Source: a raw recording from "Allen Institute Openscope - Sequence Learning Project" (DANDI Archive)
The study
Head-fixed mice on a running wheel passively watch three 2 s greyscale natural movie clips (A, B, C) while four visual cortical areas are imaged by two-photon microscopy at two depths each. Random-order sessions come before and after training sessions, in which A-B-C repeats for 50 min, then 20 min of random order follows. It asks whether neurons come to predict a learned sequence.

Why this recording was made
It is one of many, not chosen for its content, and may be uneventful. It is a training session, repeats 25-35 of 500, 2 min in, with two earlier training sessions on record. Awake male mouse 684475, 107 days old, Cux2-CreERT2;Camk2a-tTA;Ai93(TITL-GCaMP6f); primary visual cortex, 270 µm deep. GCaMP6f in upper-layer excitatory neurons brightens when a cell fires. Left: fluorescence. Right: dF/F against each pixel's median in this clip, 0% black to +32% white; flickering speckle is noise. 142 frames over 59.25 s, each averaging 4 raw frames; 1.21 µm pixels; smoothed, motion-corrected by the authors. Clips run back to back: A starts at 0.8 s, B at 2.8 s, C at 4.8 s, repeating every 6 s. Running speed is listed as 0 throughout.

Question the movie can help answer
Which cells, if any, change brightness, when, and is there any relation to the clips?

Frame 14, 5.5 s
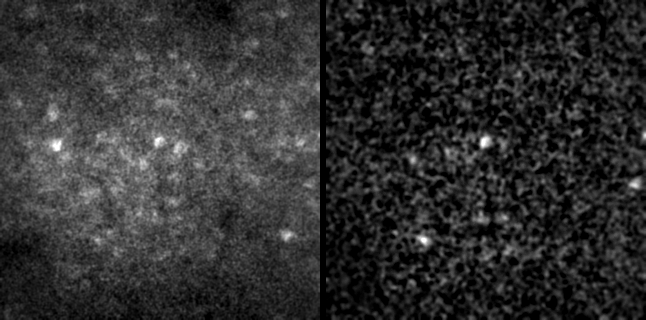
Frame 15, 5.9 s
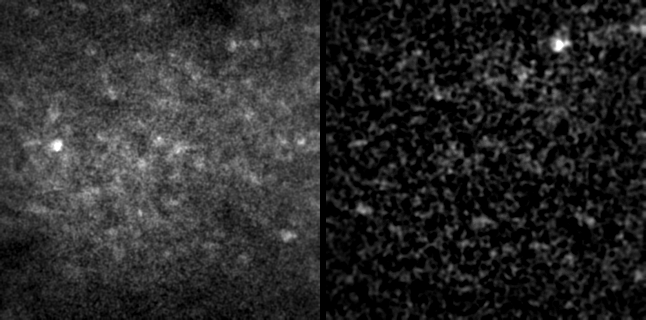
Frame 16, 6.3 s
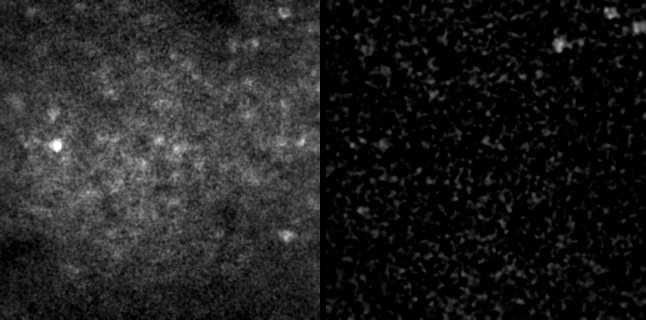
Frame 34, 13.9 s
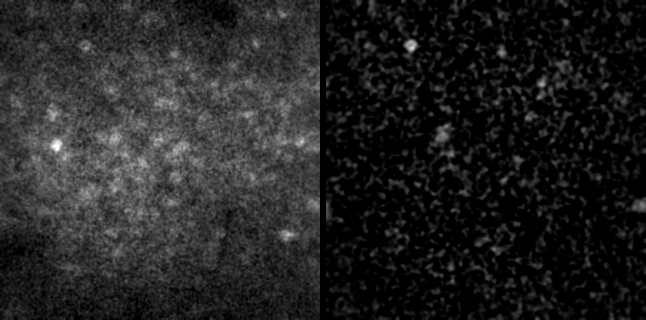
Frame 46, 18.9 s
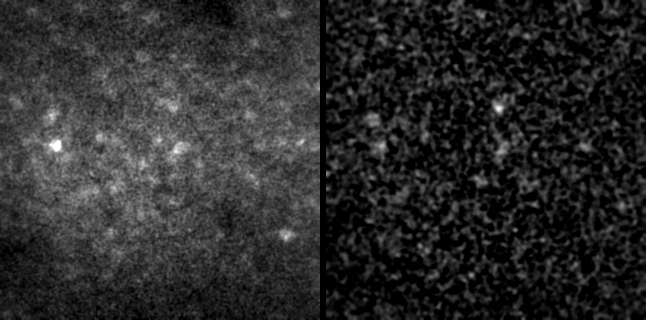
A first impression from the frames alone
A neuron answers the first B, is silent for six Bs, then answers the last three at about the same moment. Notes and frames: this cell is active 1.0-1.3 s into the first B (3.8 s) and into each of the last three (45.8, 52.1 and 58.0 s), but in none of the six between. It also bursts about as strongly at the end of the last A, before B starts. Established: natural-movie responses in mouse V1 can keep their timing while their gain varies. Inference: either the response is gated over tens of seconds by arousal, gaze or local state, or its late return, with a burst moving earlier into A, reflects changing drive during repetition. Ten repeats cannot separate gating, drift and chance. The early burst is the only hint of a shift toward expectation, and it occurs once.

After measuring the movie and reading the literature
A V1 cell answers a clip only sometimes
One mouse visual-cortex neuron fired about one second into the same film clip on four of ten repeats and stayed silent on the six between, which is the ordinary on-and-off way such cells answer repeated films.

What could not be tested comes first: pupil, gaze and the other 490 repeats are not in the data given, so the cause of the silence is open. This cell's timing preference fails correction for all 38 detected cells (Bonferroni p = 0.61) and sits at the edge of a 5% false-discovery cut.

The observation itself holds. One soma-sized spot brightens by 21-31% in 4 of 10 Bs (first, eighth, ninth, tenth), 1.0-1.4 s into the clip, at 5.9-8.5 times its noise; in the other 6 it stays within 1.2, and disc size does not matter. Position, focus and motion are stable throughout. Averaging 0.42 s per frame cannot create this, but could hide single spikes and blurs onsets; a 59 s excerpt cannot say how often such runs occur.

The early burst is not unique to the last repeat: the eighth B has one just as it begins. Only 1 of the 4 clearly starts before B, and late-A drive explains it as well as expectation does.

In two earlier movies of this mouse the same field was found (local match r = 0.86). The cell fired in 1 of 10 Bs at 105 days, again at 1.0 s, and in 0 of 6 Bs at 102 days, when its strongest burst fell in a C. It is probably a real but unreliable preference, not exclusive to B.

Intermittent locking is ordinary here. At the true 6 s period 9/23, 16/40 and 19/44 testable cells in three ABC V1 movies are locked, at false periods 3 of 410 cell-tests, and 2/40 in the random-order movie at 6 s. AM gave 1 of 6, so I claim this for V1 only. Silent gaps of five or more cycles also occur in 3 of the 4 other movies, random order included.

A shared slow state is a hint only. The other 37 cells had about twice the events in this cell's active repeats (p = 0.0095, order ignored), but respecting order p = 0.1, the rate correlation is weak (p = 0.23), and 4 of 22 cells show the relation.

The nearest paper I opened, PMC8397750, reports just this: sparse, well-timed episodes with variable gain and largely stochastic trials. PMC9481246 ties repeat-to-repeat change to pupil size. PMC10849505 covers activity near transitions after sequence training. Nothing is left as new beyond one more example. No source paper was found.

The deciding test is all 500 repeats with pupil and gaze, and late-A activity when A is not followed by B.

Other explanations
Shares below overlap where causes can combine.
Independent stochastic responding, run by chance: about 55%. For: run p about 0.024 post hoc in 38 cells; similar gaps in 3 of 4 other movies; serial-aware state test p = 0.1. Against: other cells busier in the same repeats.
Gaze moving the receptive field on and off the effective feature: about 10-15%, untested. For: all-or-none with kept timing. Against: nothing measured.
Same-phase match by chance, cell not truly B-locked: about 10%. For: fails Bonferroni; strongest burst at 102 days fell in a C (55.5 s, with a weak one at the same moment of an earlier C). Against: true-period specificity for this cell and for the population, and the 105-day event at 1.01 s.
Drift or plasticity through repetition: about 5%. Against: B1 is as strong as the last Bs. 0/6, 1/10 and 4/10 Bs over days 102, 105 and 107 are three short samples, the first in random order, so no trend can be claimed.
Learned expectation of B: about 3%. For: 1 burst clearly before B10. Against: absent before B1 and B9 and in the six silent repeats; drive from late A explains it as well; no reordered or omitted trial in this clip.
Focus, motion, light leak, neighbour contamination or display: below 3%. Against: checks.

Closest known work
Nearest: PMC8397750 (opened; Xia et al. 2021), awake mouse V1 L2/3, repeated natural movies. Sparse spiking episodes with precise timing and unstable gain; trial-to-trial variation within a session called largely stochastic. Same: the phenomenon here. Differs: 2 s clips in a fixed sequence, GCaMP6f, one minute; their emphasis is on weeks. Left as new: nothing beyond one more cell.
PMC9481246 (opened): Neuropixels, V1; similarity between repeats of a natural movie falls with change in pupil size. Same: state as a candidate cause. Differs: population measure, pupil recorded.
PMC10849505 (opened): V1 L2/3 multi-day sequence training with still images; after training more cells peak at onset or just before the next transition, and activity rises at an omitted element; ramping before the next sequence was present at baseline and unchanged. Bears on the late-A burst; differs in stimuli and in averaging over many trials.
Not opened, abstracts only: PMC8397766 (drift with natural movies) and PMC4534383 (shared gain variability).

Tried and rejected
First permutation test summed sub-threshold signal and marked single-burst cells significant; discarded for an event-based test with a locked synthetic cell (p = 0.0002) and a random one (p = 0.69) in a check, then checked at false periods. Mix-up with the neighbour at x 296, y 206, which bursts at 55.9 s: rejected, the 56.74 s footprint lies on this cell. Loss of focus or motion in the silent Bs: rejected. Neuropil as gate: flat, 844-859 units. Monotonic change in the clip: rejected, B1 is strong. Shared-state gate as the main explanation: narrowed after the serial-order test gave p = 0.1.

